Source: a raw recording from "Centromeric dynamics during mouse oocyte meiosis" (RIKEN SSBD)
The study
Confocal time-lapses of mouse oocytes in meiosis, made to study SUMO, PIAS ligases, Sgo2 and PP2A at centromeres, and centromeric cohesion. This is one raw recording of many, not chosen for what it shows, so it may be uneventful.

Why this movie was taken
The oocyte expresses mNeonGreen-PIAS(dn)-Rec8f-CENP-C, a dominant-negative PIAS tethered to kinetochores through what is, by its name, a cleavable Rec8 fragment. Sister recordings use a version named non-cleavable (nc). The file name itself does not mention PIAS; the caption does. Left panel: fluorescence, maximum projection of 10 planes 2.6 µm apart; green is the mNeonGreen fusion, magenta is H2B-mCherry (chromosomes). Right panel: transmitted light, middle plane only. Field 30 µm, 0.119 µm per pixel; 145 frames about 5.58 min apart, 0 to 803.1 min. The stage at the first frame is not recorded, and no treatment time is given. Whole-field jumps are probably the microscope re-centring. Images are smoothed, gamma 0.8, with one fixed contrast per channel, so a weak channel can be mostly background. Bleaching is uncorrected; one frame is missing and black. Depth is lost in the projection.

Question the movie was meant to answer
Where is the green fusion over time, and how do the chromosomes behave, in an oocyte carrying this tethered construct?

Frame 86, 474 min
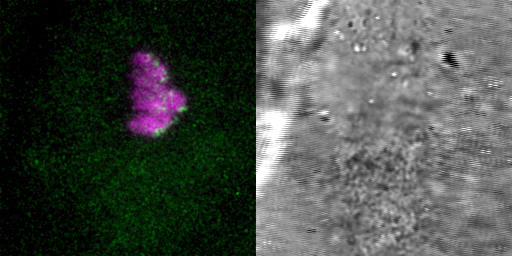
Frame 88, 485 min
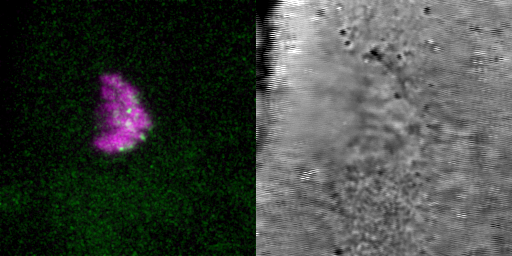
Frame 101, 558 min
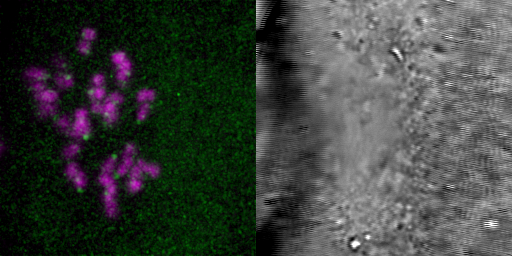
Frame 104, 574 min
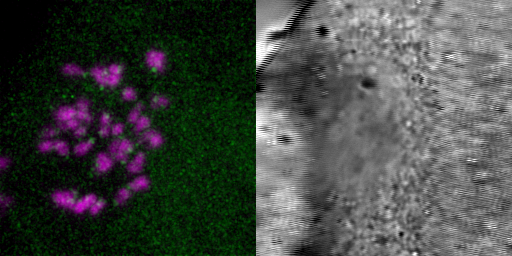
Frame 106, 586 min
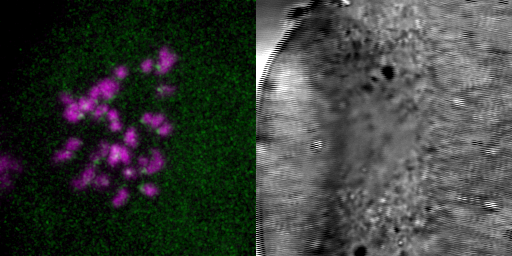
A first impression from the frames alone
Body count rises from about 20 just after anaphase I to about 25-30 later, so any loss of sister pairing probably comes after the homologues have parted. Seen: about 20 bodies lie in a well-spaced, end-on disc at 452-457 min, and about 25-30 lie in equally open arrays from 574 to 803 min, many of them short, with at most one fusion focus on several outliers. Known: about 20 sister pairs should be retained and held by protected centromeric cohesin. Inference: the earlier notes left unequal homologue segregation open, but a count near 20 straight after anaphase argues against a large excess arriving then. That leaves gradual sister splitting between about 460 and 570 min, or chromatin returning from the lobe whose profile shrank. Loss of protection during the meiosis I-II interval would be a different defect from failure at anaphase I. Hidden or overlapping bodies at 452 min, and two-lobed pairs counted twice later, remain possible.

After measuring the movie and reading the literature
Sister chromosomes fall apart between the two divisions
In this mouse egg the few chromosomes that can be seen separately just after the first division are the size of joined sister pairs, but about an hour and a half later most are half that size, so many pairs seem to have come apart before the second division, a fault this experiment was probably built to test.

A mouse oocyte should leave meiosis I with 20 chromosomes, each a pair of sisters held at the centromere until fertilisation. The first reader saw about 20 bodies just after anaphase I and 25-30 later, and suggested that pairs came apart in between.

The decisive tests, stained spreads, raw z-planes and cohesin imaging, could not be run. The count cannot carry the claim: my counter gives a median of 26 late, but 25 on this oocyte's own 20 bivalents. I therefore measured isolated bodies. One of 20 equal units should hold 5% of the H2B. Meiosis I bodies hold 5.8%; after 558 min they hold 2.8%, with 86% of 64 body-frames below 3.5%. Area agrees: 308-332 pixels at frames 82-98, 162-164 later, against 266-302 for pairs in an intact sister oocyte.

The projection could mislead by hiding overlap, by viewing bodies end-on, or by dimming those between planes 2.6 µm apart. Elongated and round bodies are both small, unsaturated frames give the same answer, and late bodies are only 11-16% dimmer than the set mean. Isolated bodies favour singles, so I claim many split pairs, not all.

Pair-sized bodies are still seen at 452-457 min and, one per frame, at about 519-541 min; at 536 min one is a V with a focus at its apex. Small bodies are common from about 552-575 min. These early bodies are few, and cohesin may have gone earlier, unseen, in compact telophase. Total H2B rose about 1.6-fold over the interval, so each body's absolute signal fell little; returning chromatin could halve the share, but not the area, and the intact oocyte brightens too.

Small bodies occur in 4 of 5 testable oocytes: 2 of 3 cleavable and 2 of 2 non-cleavable. L28 is the exception. Its intact pairs argue against a measuring artefact.

Cause is untested; no oocyte without the PIAS mutant was available. The likely one is loss of centromeric SUMO ligation after anaphase. PMC12436617, which I opened, credits that requirement to Ding et al. 2018, almost certainly the source study, which I could not open. A cleavable tether should release the inhibitor, so this oocyte is a partial exception. Residual fusion in telophase fits (3.4 in affected against 2.4 in intact), but in prometaphase II affected L22 has less than L28.

Verdict: the event is probably real and the interpretation supported, but it is what the experiment was probably built to test. What remains new is small: live timing in one oocyte, and an unexplained difference among three.

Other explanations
1. Counting or visibility artefact with 20 intact pairs, about 8%. For: 25 counted on 20 bivalents; few, crowded bodies at frame 82. Against: share and area both halve, elongated and round bodies alike, and L28 stays near 5%.
2. Return of chromatin from the polar-body lobe, about 3%. For: it would also halve each body's share, and total H2B rises about 1.6-fold from frame 82 to frames 101-109, with a bump at 103. Against: it would not halve body area; the median count is 26, not 40; L28 brightens at least as much while its bodies stay near 5%; separate chromatin remains at the left edge at frames 103-107.
3. Sisters already separated at anaphase I and lying together, about 8%. For: cohesin was not imaged and telophase chromatin is compact. Against: pair-sized isolated bodies at 82-83 and 94-98, the frame 97 V, an H2B split near half.
4. Non-specific damage (CENP-C fusion overexpression, imaging) as the cause of the same event, about 30%. For: no control without PIAS(dn) in the set; a cleavable oocyte, L22, is affected too. Against: L28, imaged the same way, stays intact.

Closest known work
Nearest paper opened: PMC12436617 (passages). It states, citing Ding 2018, that SUMO and PIAS are required for pericentromeric cohesin maintenance after anaphase I, and itself reports single sisters when separase stays active between the divisions. Same interval and outcome; different perturbation and assay. What is left: live timing in one tethered-PIAS(dn) oocyte, and differing outcomes within the cleavable construct.
Ding et al. 2018 (not in PMC searches, not opened): same system and apparently the same claim.
PMC8629431 (passages): centromeric REC8 is normally cleaved by late telophase I; its early removal gives single chromatids after meiosis I. Same outcome, at anaphase I, without SUMO.
PMC5454377 (abstract only): premature sister separation in MII from low securin with age.
PMC5612927 (abstract only): Mps1/Sgo2 protection failure in meiosis I.

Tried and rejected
Body count as proof: rejected, 25 on 20 bivalents. Focus counts per body: noise-limited. Total H2B as proof against returning chromatin: inconclusive alone, since it rises unevenly and late frames saturate in up to 224 pixels; body area was used instead. Orientation and saturation as explanations: tested and not supported. Top-20 foci contrast replaced by an area-matched ratio. A check returned no output and was rerun as checks. Correction from my first draft: frames 82-83 read 4.3, 5.2 and 5.6%, not 5.2-5.6%.

